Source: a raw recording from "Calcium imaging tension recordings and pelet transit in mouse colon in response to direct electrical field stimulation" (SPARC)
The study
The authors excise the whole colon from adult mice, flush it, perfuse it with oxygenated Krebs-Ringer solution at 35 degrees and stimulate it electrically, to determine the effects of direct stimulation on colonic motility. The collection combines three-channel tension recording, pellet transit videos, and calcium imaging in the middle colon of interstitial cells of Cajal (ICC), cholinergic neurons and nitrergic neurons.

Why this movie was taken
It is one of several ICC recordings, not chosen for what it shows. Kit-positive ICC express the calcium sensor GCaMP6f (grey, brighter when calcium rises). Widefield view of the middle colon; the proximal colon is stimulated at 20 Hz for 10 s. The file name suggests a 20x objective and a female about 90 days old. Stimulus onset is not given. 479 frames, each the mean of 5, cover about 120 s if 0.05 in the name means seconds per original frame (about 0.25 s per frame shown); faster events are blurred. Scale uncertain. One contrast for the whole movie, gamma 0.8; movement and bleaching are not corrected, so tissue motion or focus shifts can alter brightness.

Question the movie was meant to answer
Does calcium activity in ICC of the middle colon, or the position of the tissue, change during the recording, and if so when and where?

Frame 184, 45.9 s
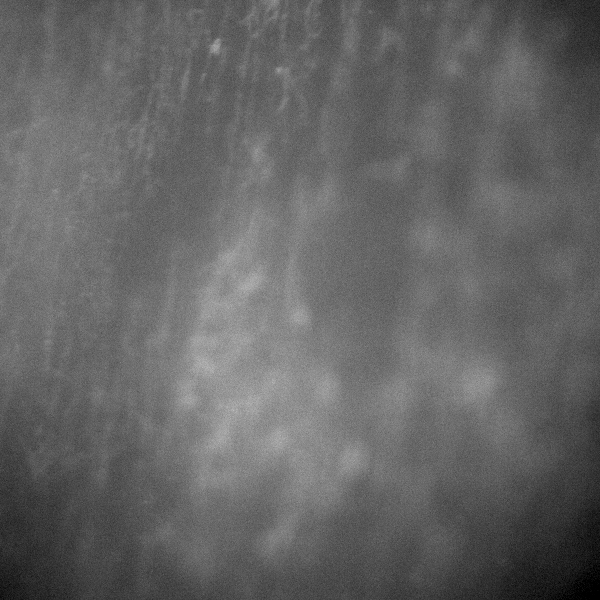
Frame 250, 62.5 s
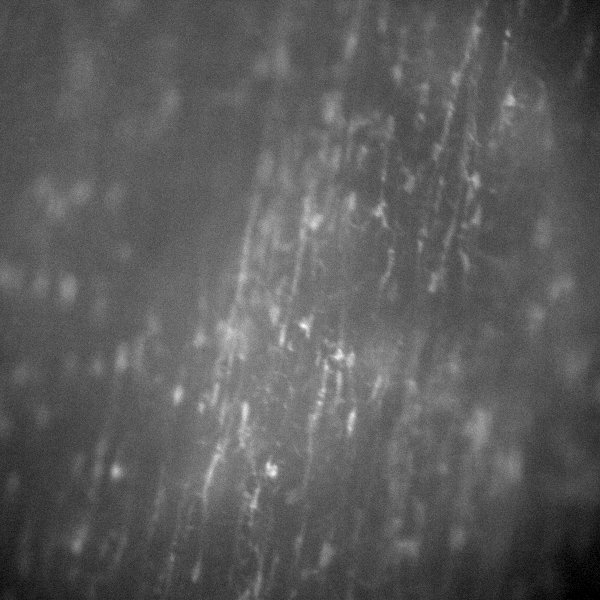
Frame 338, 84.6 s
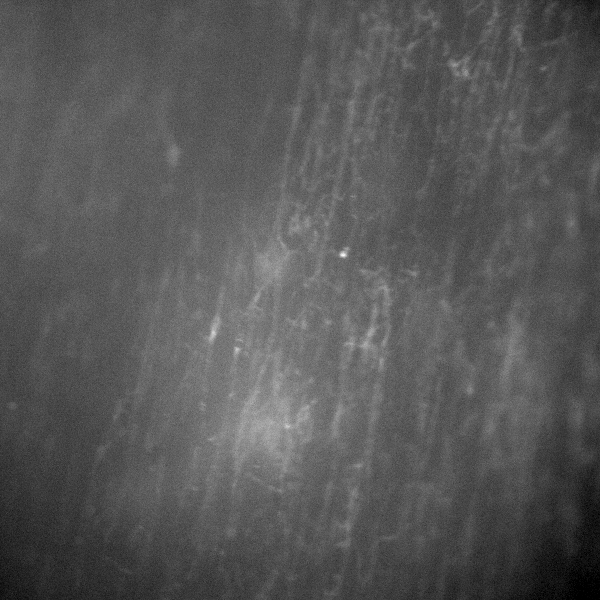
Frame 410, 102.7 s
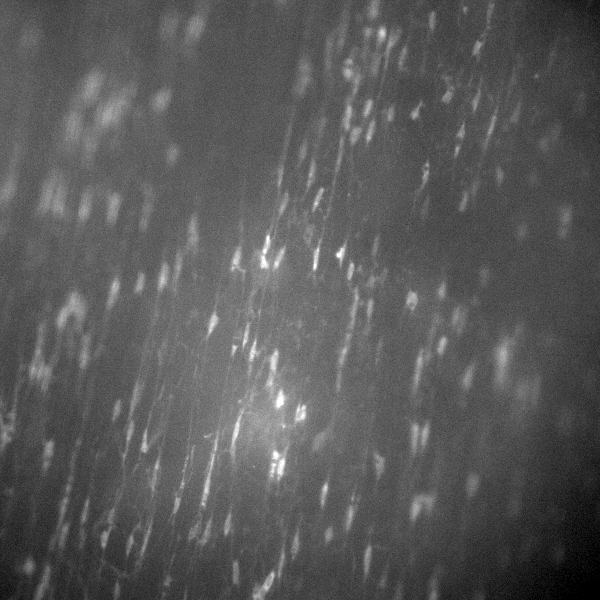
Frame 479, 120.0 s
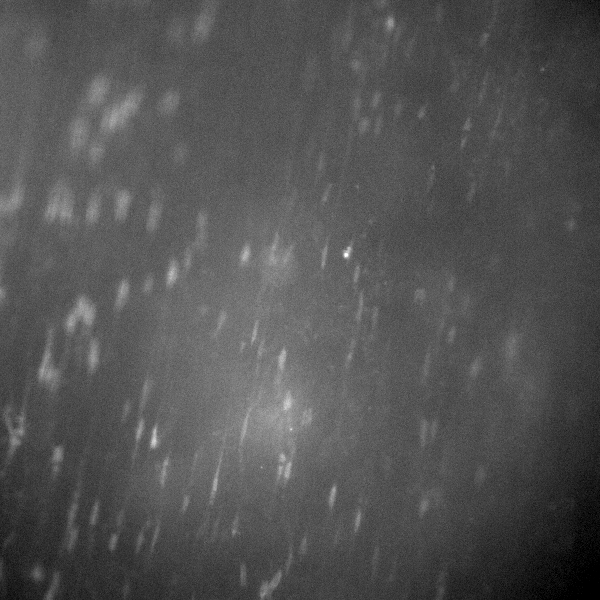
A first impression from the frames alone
Wave interval and wave spread are perturbed together but recover on different schedules. By my notes the interval shortens to 3.0-3.6 s (about 46-65 s) and is back near 4 s by about 81 s. Crossing still takes only about 0.5 s at 77-89 s, then about 1.1 s near 97-101 s and nearly 2 s at the end, against 2.5-3.3 s at the start. If the cycle length of one pacemaker set the delay between cells, the two should recover together. The lag suggests (inference) a separate, slower variable, such as cell coupling, ICC excitability, or a gradient of intrinsic frequency that was temporarily flattened. In coupled oscillators a smaller frequency gradient reduces phase delay without faster conduction. The apparent speed-up may therefore be phase alignment rather than true propagation.

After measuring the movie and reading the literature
Colon pacemaker waves nearly align, then spread again
In three of three recordings of mouse colon pacemaker cells, calcium waves that normally sweep across the field lit it almost at once after a mid-recording disturbance; whether rhythm and sweep then recover on different schedules, seen as a possibility in one recording, is not established.

What failed comes first. The finding says the rhythm of colon pacemaker cells recovers before the spread of their waves, implying a separate slow variable. That order is at best present in 1 of 3 ICC movies, and even there it is not secure. The rhythm had not recovered: intervals were 4.5 s before and still about 4.2 s at the end. If both measures are assumed to return to baseline, their time constants agree from 64 s on. If single-wave timing noise is added to one smooth curve linking interval and delay, the later rise of delay is ordinary, unless the interval has truly levelled off, in which case it is unusual at P 0.01-0.02 for curved relations and 0.10-0.11 for a straight one. The record is too short to say which. Tests that would decide (unstimulated tissue, known stimulus time, blockers, cut strips, longer recording) cannot be run here.

What is seen is firmer. Before the disturbance, waves sweep the field in about 2.5 s per 540 px; afterwards they light it almost at once, or slightly in reverse, and arrive every 3.1-3.8 s. In the main movie the spread then regrows steadily to 1.4-1.6 s by 120 s while the interval creeps from 4.0 to 4.2 s. The collapse appears in 3 of 3 ICC movies. In 22_0516 the delay stays near zero while the interval partly rises; in 21_0210 both are close to normal at the end, without the interval leading. Frame averaging did not create the change, since averaging two more frames leaves the delays unchanged, and tissue is near its starting position after 75 s. Waves at 45-63 s, when tissue moves and blurs, are poorly measured.

Mechanism is untested. My preferred reading is that the network's cells come nearly into phase when their frequency differences shrink, then drift apart again. The spread regrows about 0.15 s per cycle, so an edge-to-edge interval difference of 3-4% suffices. A hand-tuned chain with fixed coupling shows that a lag needs no second slow variable, but it recovers faster than the tissue. A temporary shift of the wave source remains a serious rival for the first waves.

The nearest opened paper, PMC4740389, already states that apparent speed in ICC networks changes as phase differences change, up to infinite speed at synchrony. What remains new is an imaged example in stimulated colon. The record reports no such analysis. I call this a new case of a known kind, with the two-schedule claim unproven.

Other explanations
1. Separate slow variable (coupling, excitability): about 12%. For: time effect at matched interval. Against: not significant by slope under a noisy single curve heading to baseline, 1 of 3 movies, nothing measured coupling.
2. Wave source moved towards or across the field and drifted back: about 20%. For: reversed sign, oblique directions and curvature at 55-70 s; other movies also show reversed or curved fronts. Against: later main-movie fronts are flat with direction within about 20 degrees.
3. Plain dependence of crossing time on interval, no phase memory: about 13%. For: correlation and monotone fit. Against: within baseline the correlation is weak or negative (-0.12 to -0.46); faster rhythm normally slows conduction (established knowledge).
4. Motion, focus or sampling: about 5% for waves after 75 s, higher at 45-63 s.
5. Drift unrelated to the stimulus: cannot be excluded.

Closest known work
Nearest: PMC4740389 (opened, passages), weakly coupled oscillator model of small-intestine ICC. Same: waves can be phase waves, full synchrony means infinite apparent speed, and speed varies as phase differences change in time. Differs: model, small intestine, no post-stimulus recovery. Left as new: imaged near-synchrony and later re-spreading of ICC calcium waves in stimulated mouse colon, 3 of 3 movies for the collapse.
PMC8675931 (opened, passages): gastric ICC chain; lag and frequency can be changed separately by coupling; model of stomach, no stimulus time course.
PMC7806270 (opened, passages): propagating colonic submucosal ICC calcium waves at about 15 per min; no stimulus-linked change of spread in passages read.
PMC10933420 (opened, passages): pig jejunum pacing; pacing response lasts about 5 cycles; direct slow-wave pacing.
PMC4021129 (opened, passages): speed and frequency of neural motor complexes, not ICC waves.
PMC7494877 (abstract only): phase differences at frequency steps in small intestine.

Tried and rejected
Delay fits with free asymptote: not identifiable. Left and right local intervals: too noisy per wave. Plane fits at 48-63 s: unreliable from motion and few tiles. Wave-by-wave matching in 21_0210 after about 104 s: inconsistent, replaced by windowed cross-correlation. My first reading, that matched intervals prove a lag, was weakened by smoothing and the noise null. Tests that cannot be run: unstimulated control, stimulus alignment, coupling or nerve blockers, cut strips, full-rate registered data. Neuron movies not opened: they do not show ICC wave delay.

